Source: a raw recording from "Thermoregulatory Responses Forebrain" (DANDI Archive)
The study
The authors image the forebrain of head-fixed larval zebrafish by two-photon microscopy, one plane at a time, while a laser warms them in a randomly fluctuating wave and the tail is tracked, to study thermoregulatory responses.

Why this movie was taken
It is one plane (9 of 30, ventral forebrain) from one 5-day-old mitfa-/- fish, in a collection sampling many planes and fish; it was not chosen for its content. Left: green, nuclear GCaMP6s (elavl3:H2B, nearly all neurons), brightening slowly with activity; magenta, a still mean image of vglut2a:mCherry (glutamatergic neurons). Right: GCaMP6s rise above each pixel's 30th percentile, noise-scaled; speckle is photon noise, and edges can flash when fish or eyes move. Midbrain, autofluorescent skin and eyes may be in view. 150 frames, 0-250 s, about 1.7 s apart (four raw frames averaged, then smoothed over neighbours); pixels 1 µm; no motion or bleaching correction. Temperature: 26.1 °C at 0 s, peaks 27.5 (32-36 s), 27.2 (116 s), 27.6 (192 s); lows 25.8 (56 s), 25.0 (88 s), 25.2 (140 s), 25.8 (212 s). Tail movements (s): 9-15, 23, 27-35, 62-68, 71-74, 95-104, 107-111, 116-120, 150-159, 187-198, 231-233.

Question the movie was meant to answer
Does neuronal activity in this plane change with temperature or tail movements, and if so where and when?

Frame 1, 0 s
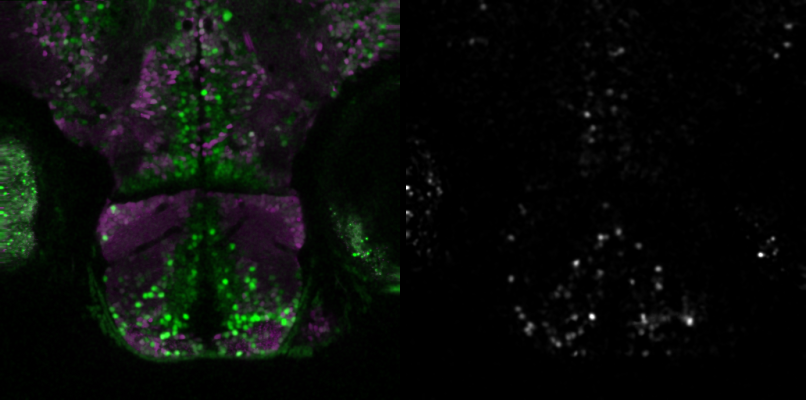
This plane cuts through the forebrain of a 5-day-old larva. The olfactory bulbs and telencephalon lie toward the snout. A dark cleft separates them from the diencephalon, probably thalamic and perhaps preoptic territory, and part of the midbrain probably flanks it. The cleft is probably the anterior intraencephalic sulcus, into which the caudal telencephalic wall bulges by this age (PMC3520737). Retina lies to either side. vglut2a:mCherry marks glutamatergic cells and their processes, strong in the caudolateral telencephalon, likely pallium, and in the olfactory bulbs. The midline telencephalic column has nuclear GCaMP6s but little mCherry, as expected of a largely inhibitory subpallium.

When a neuron fires, calcium enters and reaches the nucleus, so H2B-GCaMP6s reports activity over seconds and blurs single spikes. In other work, brainstem and forebrain circuits help larval zebrafish adjust swim rate and turning to temperature (PMC12151342). The fluctuating warming tests whether cells here follow temperature, its rate of change, or the swimming itself.

At 26.1 °C, before the first tail movement, activity is sparse. Scattered telencephalic and bulb neurons are above their own baseline, most strongly in the rostral telencephalon on one side, while a few diencephalic midline cells are weakly raised. This may be spontaneous firing, or activity carried over from temperature or swimming just before, since the clip begins partway through a longer recording. Bright nuclei alone could reflect high expression, and retinal flicker could reflect eye movement.

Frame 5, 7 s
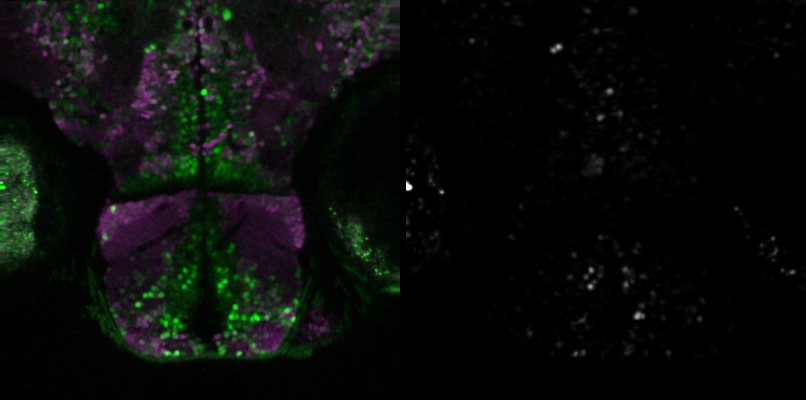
The telencephalon is switching between sets of active neurons. Scattered cells that were raised at the start, including the strongest rostrolateral one, fade together over about 5 s while the temperature climbs from 26.1 °C to nearly 27.0 °C. This shared decline fits nuclear calcium and GCaMP6s relaxing after a common earlier burst, perhaps because warming removes whatever drove these cells. Bleaching alone would not dim them so selectively while others brighten.

From about 5 s, small groups on both sides of the telencephalic midline rise, clearest by 7 s, along with a rostral pair on one side. The medial groups lie in the mCherry-poor column, so they are probably subpallial, perhaps inhibitory, neurons sharing input across the hemispheres. In the diencephalon, a faint paramedian cluster just behind the cleft climbs slowly on one side, and a more caudal, lateral pair switches on.

These rises precede the first recorded tail movement at 9 s, so they cannot be feedback from it. They accompany warming, which makes heat drive a good candidate, though movement preparation or spontaneous activity remains possible.

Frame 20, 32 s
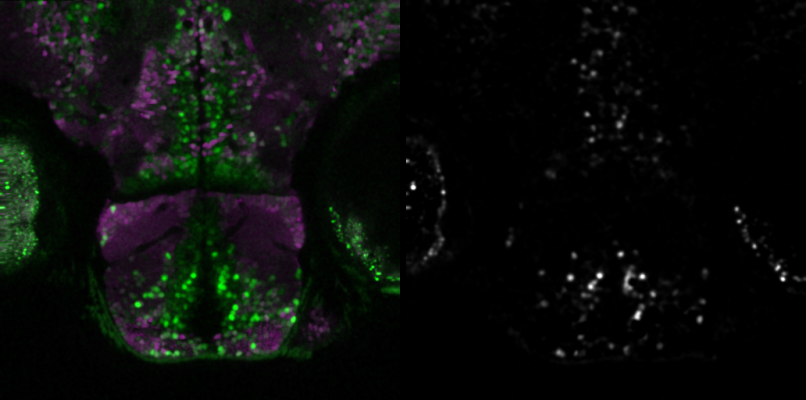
The same medial telencephalic groups have been recruited twice, both times with warming, so they probably share a heat-related input. Cells on both sides of the midline peak around 10 s, just after temperature reaches 27.0 °C at 8 s, then give way to a more scattered set as it dips to 26.5 °C by 16 s. They return from 23 s as it climbs again and are strongest at 32 s, at the 27.5 °C peak. Swimming accompanies both peaks and could add drive, but each rise begins before the longer bout.

The diencephalon behaves differently. The paramedian cluster behind the cleft and the caudal pair fade by 15 s, while cells in columns beside the midline rise at 15 s, are quiet at 20-27 s and rise again at 32 s. Both rises fall around swimming bouts, suggesting motor-related or arousal input. One very bright neuron beside the diencephalic midline does the reverse: it loses half its signal during the 9-15 s bout, recovers by 20 s and dims again from 27 s, as if inhibited during swimming. Both retinal margins flash at 32 s, however, so tissue movement could contribute to the later changes.

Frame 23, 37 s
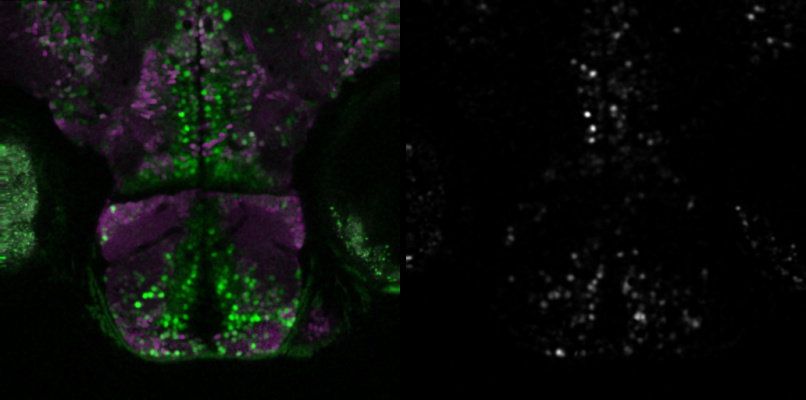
The forebrain's balance shifts from the medial telencephalon to the diencephalon as the swimming bout ends at about 35 s. The paired medial telencephalic groups hold until 34 s, then fade by 37 s, leaving weaker, scattered activity. Temperature stays at its peak until 36 s, so their decline argues against simple tracking of warmth; adaptation to heating or loss of movement-related drive would fit better. However, both retinal margins fade alongside them, and one medial signal is a crescent hugging a dark spot, as expected from a displaced bright nucleus. The earlier note's 32 s telencephalic peak may therefore be partly tissue movement.

In the diencephalon, a paramedian row of cells, mainly on one side, brightens from 34 s and stays high at 37 s as the retinal flashes subside. Movement explains this poorly, so sustained firing is likely, though slow nuclear calcium could outlast a brief burst. A small lateral group, probably midbrain, joins at 35 s. Their drive could be the peak warmth or the bout just finished.

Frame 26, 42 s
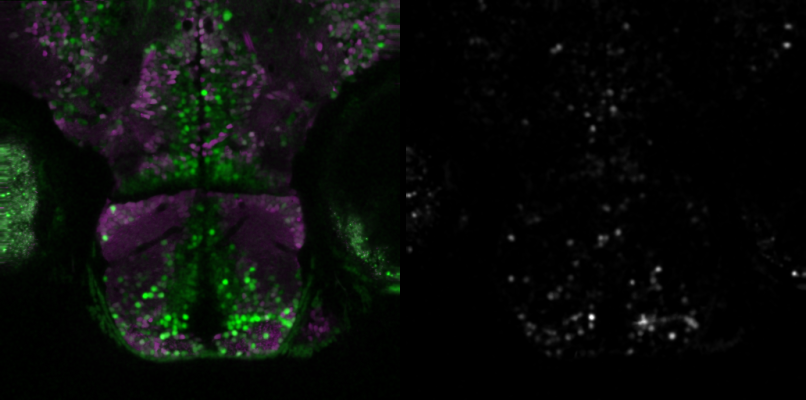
With swimming over and no tail movement recorded, the forebrain hands activity from the paramedian diencephalon to the rostral telencephalon as the temperature comes off its peak, from 27.5 °C at 36 s to 26.9 °C at 40 s. The diencephalic row dims from 39 s and is weak by 42 s, so the sustained firing suggested earlier now looks less likely than a brief burst followed by slow nuclear calcium decay. The bright midline neuron that dimmed during the bout is back to full strength by 40 s, so it again runs opposite to swimming.

In the telencephalon, the remaining medial cells fade. One neuron beside the midline near the olfactory bulbs brightens steadily from 37 s, while a cluster across the midline strengthens and small caudal medial groups appear by 40 s. Cooling could drive these cells, directly or by releasing them from heat-driven inhibition; post-swim or spontaneous activity is also possible.

The compact midline neuron is the best evidence for real firing. The opposite cluster extends laterally as a band of closely packed nuclei and climbs smoothly through 42 s. Tissue settles mainly between 35 and 39 s, as the bout ends, so settling may contribute to the start of this exchange but explains the later rise less well.

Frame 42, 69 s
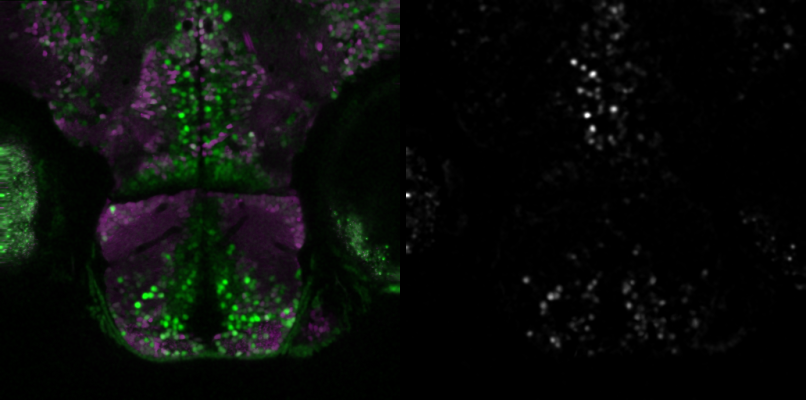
The forebrain passes through a telencephalic episode during cooling and then a diencephalic one around swimming. With no tail movement recorded, rostral cells on both sides near the olfactory bulbs and a compact caudal midline cluster strengthen together to about 47 s, then fade from 50 s and are weak by 55-60 s. Temperature falls steeply to 26.0 °C at 48 s but only another 0.2 °C by 56 s, so the cells fade as cooling slows rather than when it is coldest. A response to the rate of cooling fits well; spontaneous activity remains possible. The streaked band resolves into separate spots and fades alongside cells across the midline, so tissue settling explains little of it.

During the 62-68 s bout, medial telencephalic groups reappear bilaterally by 64 s, while the diencephalon stays faint. By 69 s, paramedian diencephalic cells are strongly active, mainly on one side, without a broad retinal flash, and the bright midline neuron has dimmed to less than half. As at 34-37 s, the paramedian cells are strong around a bout's end, favouring swim-related or arousal input, though the slight rewarming to 26.2 °C at 64 s could also drive them.

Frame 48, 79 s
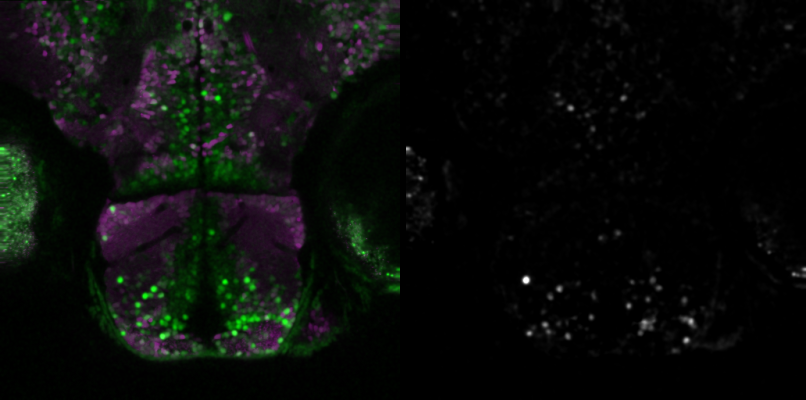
The paramedian diencephalon shuts down while the rostral telencephalon stays active, the same order as after the 27-35 s bout. The diencephalic row dims smoothly from about 70 s and is mostly gone by 79 s, its two most rostral bright cells lasting longest. It gets no visible boost from the 71-74 s tail movements, so swimming alone does not drive these cells, weakening the swim-related reading I favoured. A burst before 70 s followed by slow nuclear calcium decay fits, perhaps tied to the preceding rewarming. The bright midline neuron stays dim until 74 s, then begins to recover.

Telencephalic neurons follow separate time courses. One lateral cell climbs from 69 s to become the strongest by 79 s, another nearer the bulb peaks and fades, a medial pair flanking the midline flares at 72-74 s, and two caudal midline cells rise by 76 s. This staggered, cell-by-cell timing favours real firing. Temperature eases from 26.2 °C at 68 s to 25.8 °C at 76 s and then holds, so mild cooling could contribute, as could spontaneous activity. At 79 s a flash at one eye accompanies a slight pattern switch, suggesting eye or tissue movement.

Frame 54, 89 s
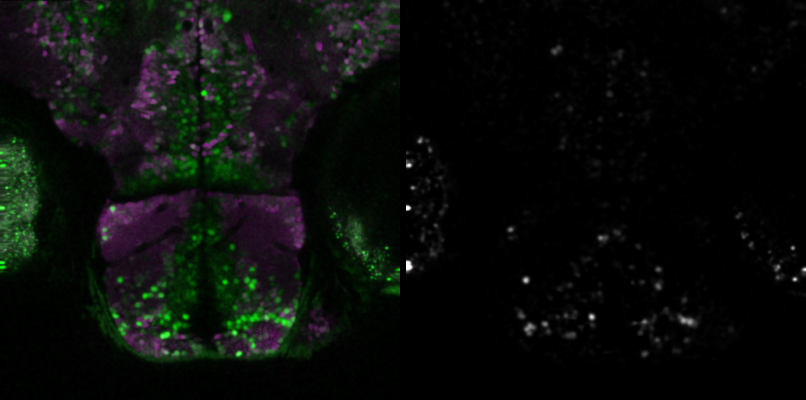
The rostral telencephalon stays active as the water cools toward its 88 s low, with no tail movement recorded, so this activity doesn't need swimming. Its strongest lateral neuron holds to 87 s, while a cluster nearer the bulb on the same side strengthens by 86 s. In the lateral, mCherry-rich pallium, one cell brightens progressively from about 84 s, a gradual local rise that probably reflects firing. In the diencephalon, the last two bright paramedian cells fade, while a small caudal pair rises from 84 s and dims by 89 s. Cooling or spontaneous activity could drive these rises.

Between 87 and 89 s the lateral telencephalic neuron dims abruptly, medial telencephalic cells appear, both retinas flash and the skin signal near the snout vanishes. Nuclear calcium shouldn't clear that fast, so the fish or its eyes probably moved, and this switch is poor evidence for a cold response. The earlier one-eye "flash" persisted to about 86 s, suggesting a held eye or tissue position.

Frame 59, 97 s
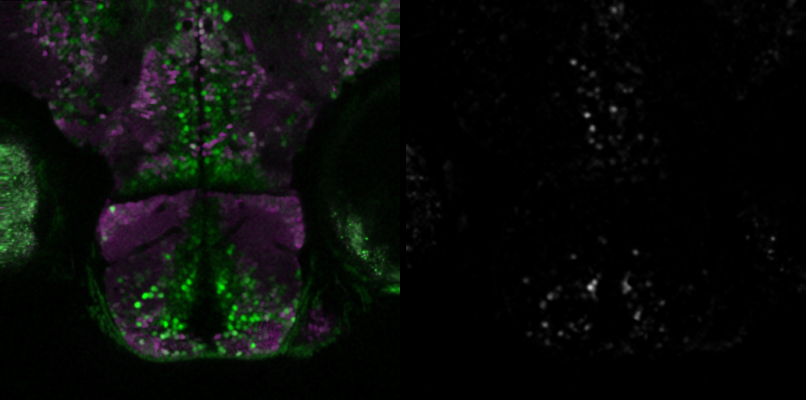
The forebrain moves from rostral telencephalic activity without swimming to joint medial telencephalic and diencephalic activity as a bout begins at 95 s. Rostral telencephalic neurons near the bulbs stay raised to 92 s, then dim by 96 s. Both retinas also peak at 91 s and subside by 94 s, so some of this rise and fall may be a held, then released, eye or tissue position. One compact neuron near the caudal telencephalic midline peaks at about 92 s and fades gradually, so it is better evidence of firing.

From 96 s, medial telencephalic groups return on both sides, and by 97 s paramedian diencephalic cells brighten, mainly on one side. The retinas stay quiet, making tissue movement a weaker explanation here than at 32 s. The diencephalic rise comes early in the bout, not around its end as before, which revives a swim-related or arousal drive. Temperature is probably climbing from its 88 s low, however, so rewarming, alone or combined with swimming, remains possible.

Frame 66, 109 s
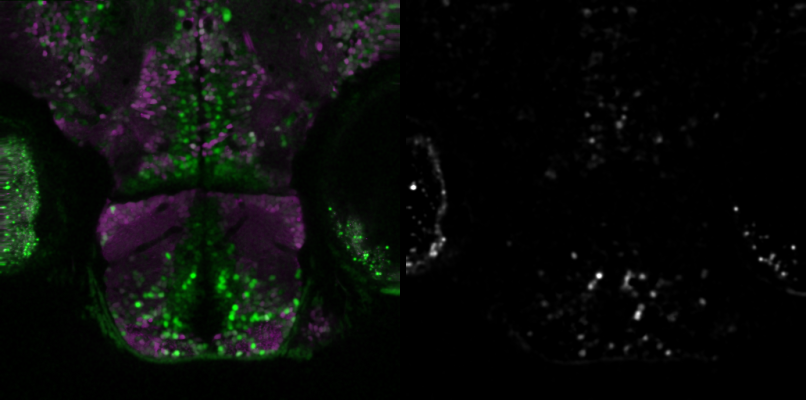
The telencephalon and paramedian diencephalon separate after rising together. The diencephalic cells strengthen to 99-101 s, mid-bout, mainly on one side, then dim by 104 s and are weak by 106 s. Temperature has levelled at 26.2 °C from 100 to 104 s, so the end of rewarming could withdraw their drive, as could adaptation to swimming. When temperature climbs again and swimming restarts at 107 s, only a few diencephalic cells rise again, weakly, by 109 s, so neither drive works consistently. The bright midline neuron stays at less than half its usual level through both bouts and the short gap between them.

Medial telencephalic neurons remain raised on both sides, dipping at 106 s and strengthening again by 109 s with the new warming and bout, and one compact cell beside the midline stays strong to 109 s, so activity there outlasts the diencephalic burst. Its neighbours fade while another cell brightens between 101 and 104 s. The retinal pattern changes from about 104 s and then strengthens in both eyes, suggesting an eye or tissue shift. That shift may have sharpened the diencephalic drop, though its half-time of about 5 s matches other bursts here and fits nuclear calcium clearing.

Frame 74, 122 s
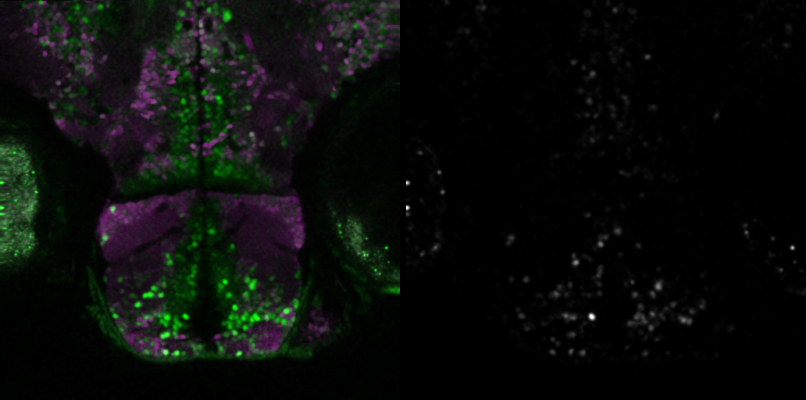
The medial telencephalon holds its activity through the warmest moment, then gives way to a scattered rostral set as the water begins to cool during the next bout. Its paired groups stay strong from 111 to 116 s with no tail movement recorded, while temperature climbs from 27.0 °C at 112 s to 27.2 °C at 116 s, and several neighbours on one side join by 114-116 s, a gradual recruitment that could be firing driven by warming. They weaken from 117 s, once temperature turns down to 26.7 °C at 120 s, so the 116-120 s bout doesn't sustain them and their fall is what heat drive would predict.

Both retinas fade over the same period, different telencephalic nuclei become visible, and the crescent around a dark spot vanishes, so a tissue shift probably contributes. A similar crescent and retinal glow accompanied these groups at 32 s, so movement tempers both cases.

One compact rostral midline cell strengthens to 122 s and may be firing as cooling starts. The paramedian diencephalon gives a small burst at about 121 s, as the bout ends, far weaker than after the longer bouts. The bright midline neuron recovers by 116 s and dims again with the bout.

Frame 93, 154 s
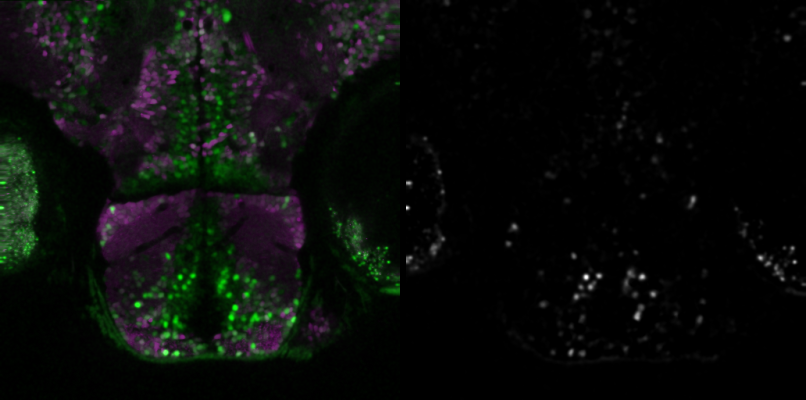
The rostral telencephalon dominates while the larva cools without swimming, then yields to the medial telencephalon after temperature turns at 140 s. The compact rostral midline neuron stays strong to about 139 s, while a lateral cluster near one bulb builds from 133 s, peaks at 139 s and is fading by 144 s. Both are weak by 149 s, so they rise while temperature falls and fade once it stops. This resembles the 69-89 s and 40-50 s cooling episodes, making cooling-related drive the leading explanation.

In the diencephalon, the bright midline neuron stays raised from about 126 s to the start of the 150 s bout, then falls to about 40% by 154 s, as in earlier bouts, so swimming probably inhibits it. Small paramedian groups and a caudal pair flare at 134-138 s, without swimming or rewarming, and are gone by 141 s.

Medial telencephalic cells reappear on both sides at 149 s, about when the 150-159 s bout starts, and strengthen by 154 s as temperature rises through 26.1 °C. The crescent and retinal glow return too, so tissue displacement probably contributes. The paramedian diencephalon is still faint at 154 s, four seconds into the bout.

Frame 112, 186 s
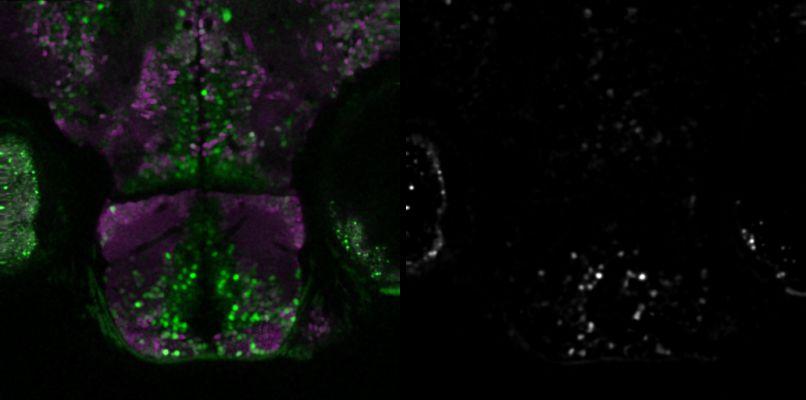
The paramedian diencephalon joins this bout, but late. Columns of cells on both sides of the midline are bright at 159 s, as swimming ends, and nearly silent by 164 s. The burst again falls around a bout's end, as at 34-37 and 69 s, favouring delayed swim-related or arousal input, although temperature also stops rising at about 160 s. It is more bilateral than before, and both retinas are dimmer or unchanged, so displacement explains it poorly. The bright midline neuron, at its lowest at 156-158 s, is fully back by 164 s and steady to 186 s with no swimming.

The medial telencephalon gives way to a weak rostral set at 164-171 s, as temperature eases from 26.5 to 26.3 °C, then returns by 176 s and strengthens to 186 s with no tail movement recorded. The crescent returns too, so a tissue shift probably contributes to the switch. From 176 to 186 s, however, the crescent and retinal spots stay put while individual medial neurons brighten, which favours firing. Temperature climbs from 26.3 °C at 168 s to 26.9 °C at 184 s, so warming could drive them, as at 111-116 s; preparation for the 187 s bout is also possible.

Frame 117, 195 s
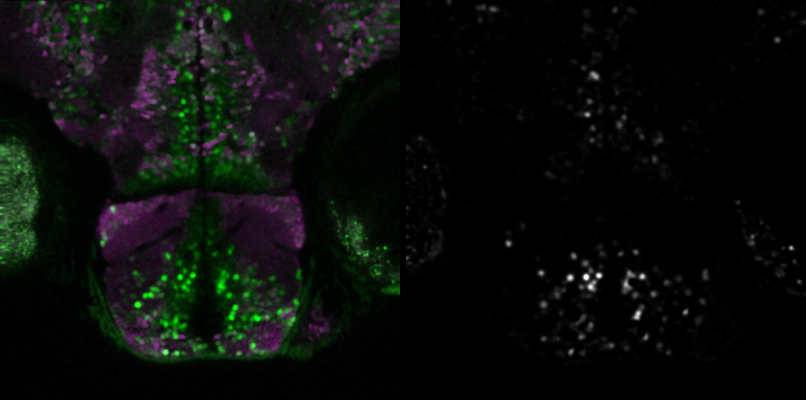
The medial telencephalon intensifies as swimming begins and warmth peaks, and the diencephalon joins a few seconds later. Medial cells on both sides, already raised before the 187 s bout, climb smoothly to 191-193 s, and a lone cell at the lateral edge of the mCherry-rich pallium rises with them. The retinas and the crescent barely change through 191 s, so firing explains this gradual recruitment better than displacement does. Its start before the bout favours warming or movement preparation, with swimming perhaps adding drive.

In the diencephalon, two opposite changes follow swim onset. The bright midline neuron falls from 188 s to less than a third of its level by 193 s, before any large tissue shift, which is the clearest sign yet that it is silenced during swimming. A few paramedian neurons brighten from about 190 s on both sides, some strongly, and more are rising at 195 s. Swimming or peak warmth could recruit them.

Between 193 and 195 s both retinas fade, the lateral cell and crescent dim and more scattered telencephalic nuclei appear, probably partly an eye or tissue shift. The first diencephalic rise preceded it.

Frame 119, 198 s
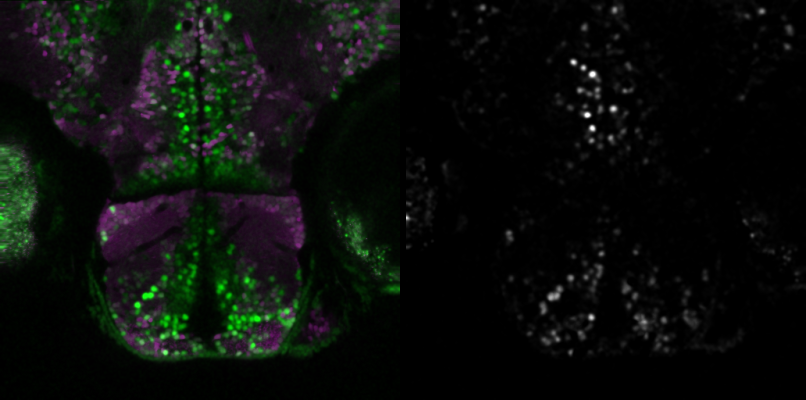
The larva's paramedian diencephalon bursts as swimming stops, while the medial telencephalon loses activity and temperature starts down from its 192 s peak. Compact diencephalic neurons beside the midline, in tissue with little mCherry, mostly on one side and including a rostral row of three, more than double their signal from 195 to 198 s, and small caudal groups join. This again puts the burst at a bout's end, as at 37, 69 and 159 s, and the same cells take part, so delayed swim-related or arousal drive fits. The bright midline neuron beside them stays at its swim-time low.

In the telencephalon, the paired medial groups fade by about a third over the same steps, while scattered rostral and lateral cells brighten, including a row on one side. Loss of warming or of swim drive could withdraw the medial cells, and onset of cooling could recruit the rostral ones, as it may have in earlier cooling episodes. However, one retina's outline shifts, the skin signal changes sharply between 193 and 198 s and partial rings surround dark spots, so a plane shift probably exaggerates the telencephalic exchange. The diencephalic burst recruits cells seen in earlier bursts without such a shift, which favours firing.

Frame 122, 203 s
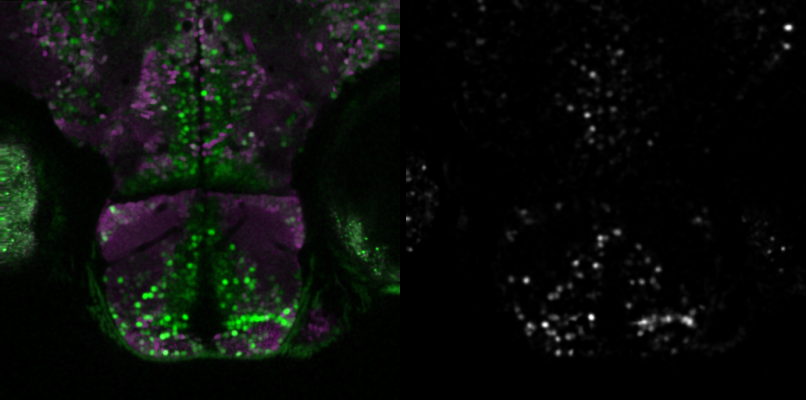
The paramedian diencephalon shuts down after swimming ends, while the rostral telencephalon is recruited as the water cools. The diencephalic cells were strong at the bout's end, as at 37, 69 and 159 s, and lose half their signal within about 5 s with no further swimming, as expected of nuclear calcium clearing after a burst. The bright midline neuron does the opposite, rising about threefold between 198 and 203 s to its resting level.

In the telencephalon, one compact neuron beside the midline stays bright, while a transverse band near one olfactory bulb builds from 196 s to a plateau at 201-203 s, as temperature falls from 27.4 °C at 196 s to 26.2 °C at 204 s. A caudal midline cluster climbs alongside. A similar band and cluster followed the 27-35 s bout during cooling, so cooling or the post-swim state may recruit them. The main tissue displacement is over by about 198-200 s, so it may exaggerate the start of this exchange but explains the continuing rise less well. Two lateral cells, probably midbrain, also brighten, peaking at about 200 s.

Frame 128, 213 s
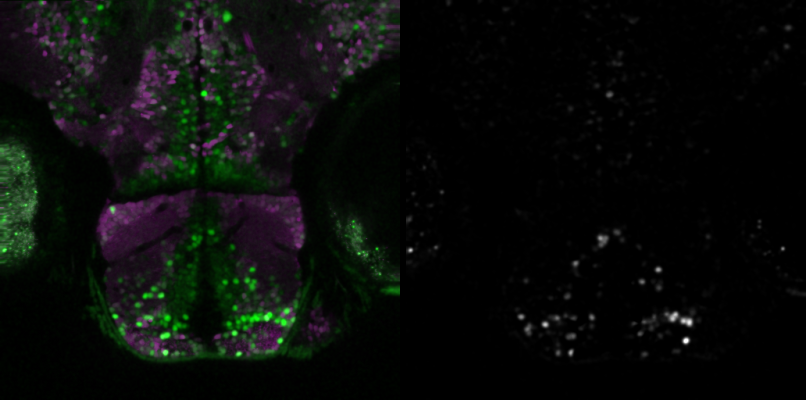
The rostral telencephalon stays active as the larva cools without swimming, but its active set narrows. The compact midline neuron fades steadily from 203 s, as do many medial cells, while a caudal midline cluster peaks at 208-210 s and then dims. The same pairing of rostral cells with a caudal midline cluster appeared near 47 s and also weakened as temperature levelled off. Here temperature falls 0.3 °C from 204 to 208 s but only 0.1 °C by 212 s, so drive from the rate of cooling gains support. Near one bulb, the streaked band gives way to separate bright nuclei, and a neighbouring cell climbs from 208 s; this asynchrony favours firing.

In the diencephalon, leftover swim-period activity fades by 205 s, then a broader paramedian set flares on both sides at 206-210 s and is nearly gone by 213 s. Most of these cells are not the ones that burst at the end of swimming; they overlap instead with the 136 s flare, which also came late in cooling without swimming. So neither swimming nor warming is required, and late cooling or spontaneous bursting could drive this second set. The retinas don't flash, and slight local tissue movement may contribute to the quick decline after 210 s.

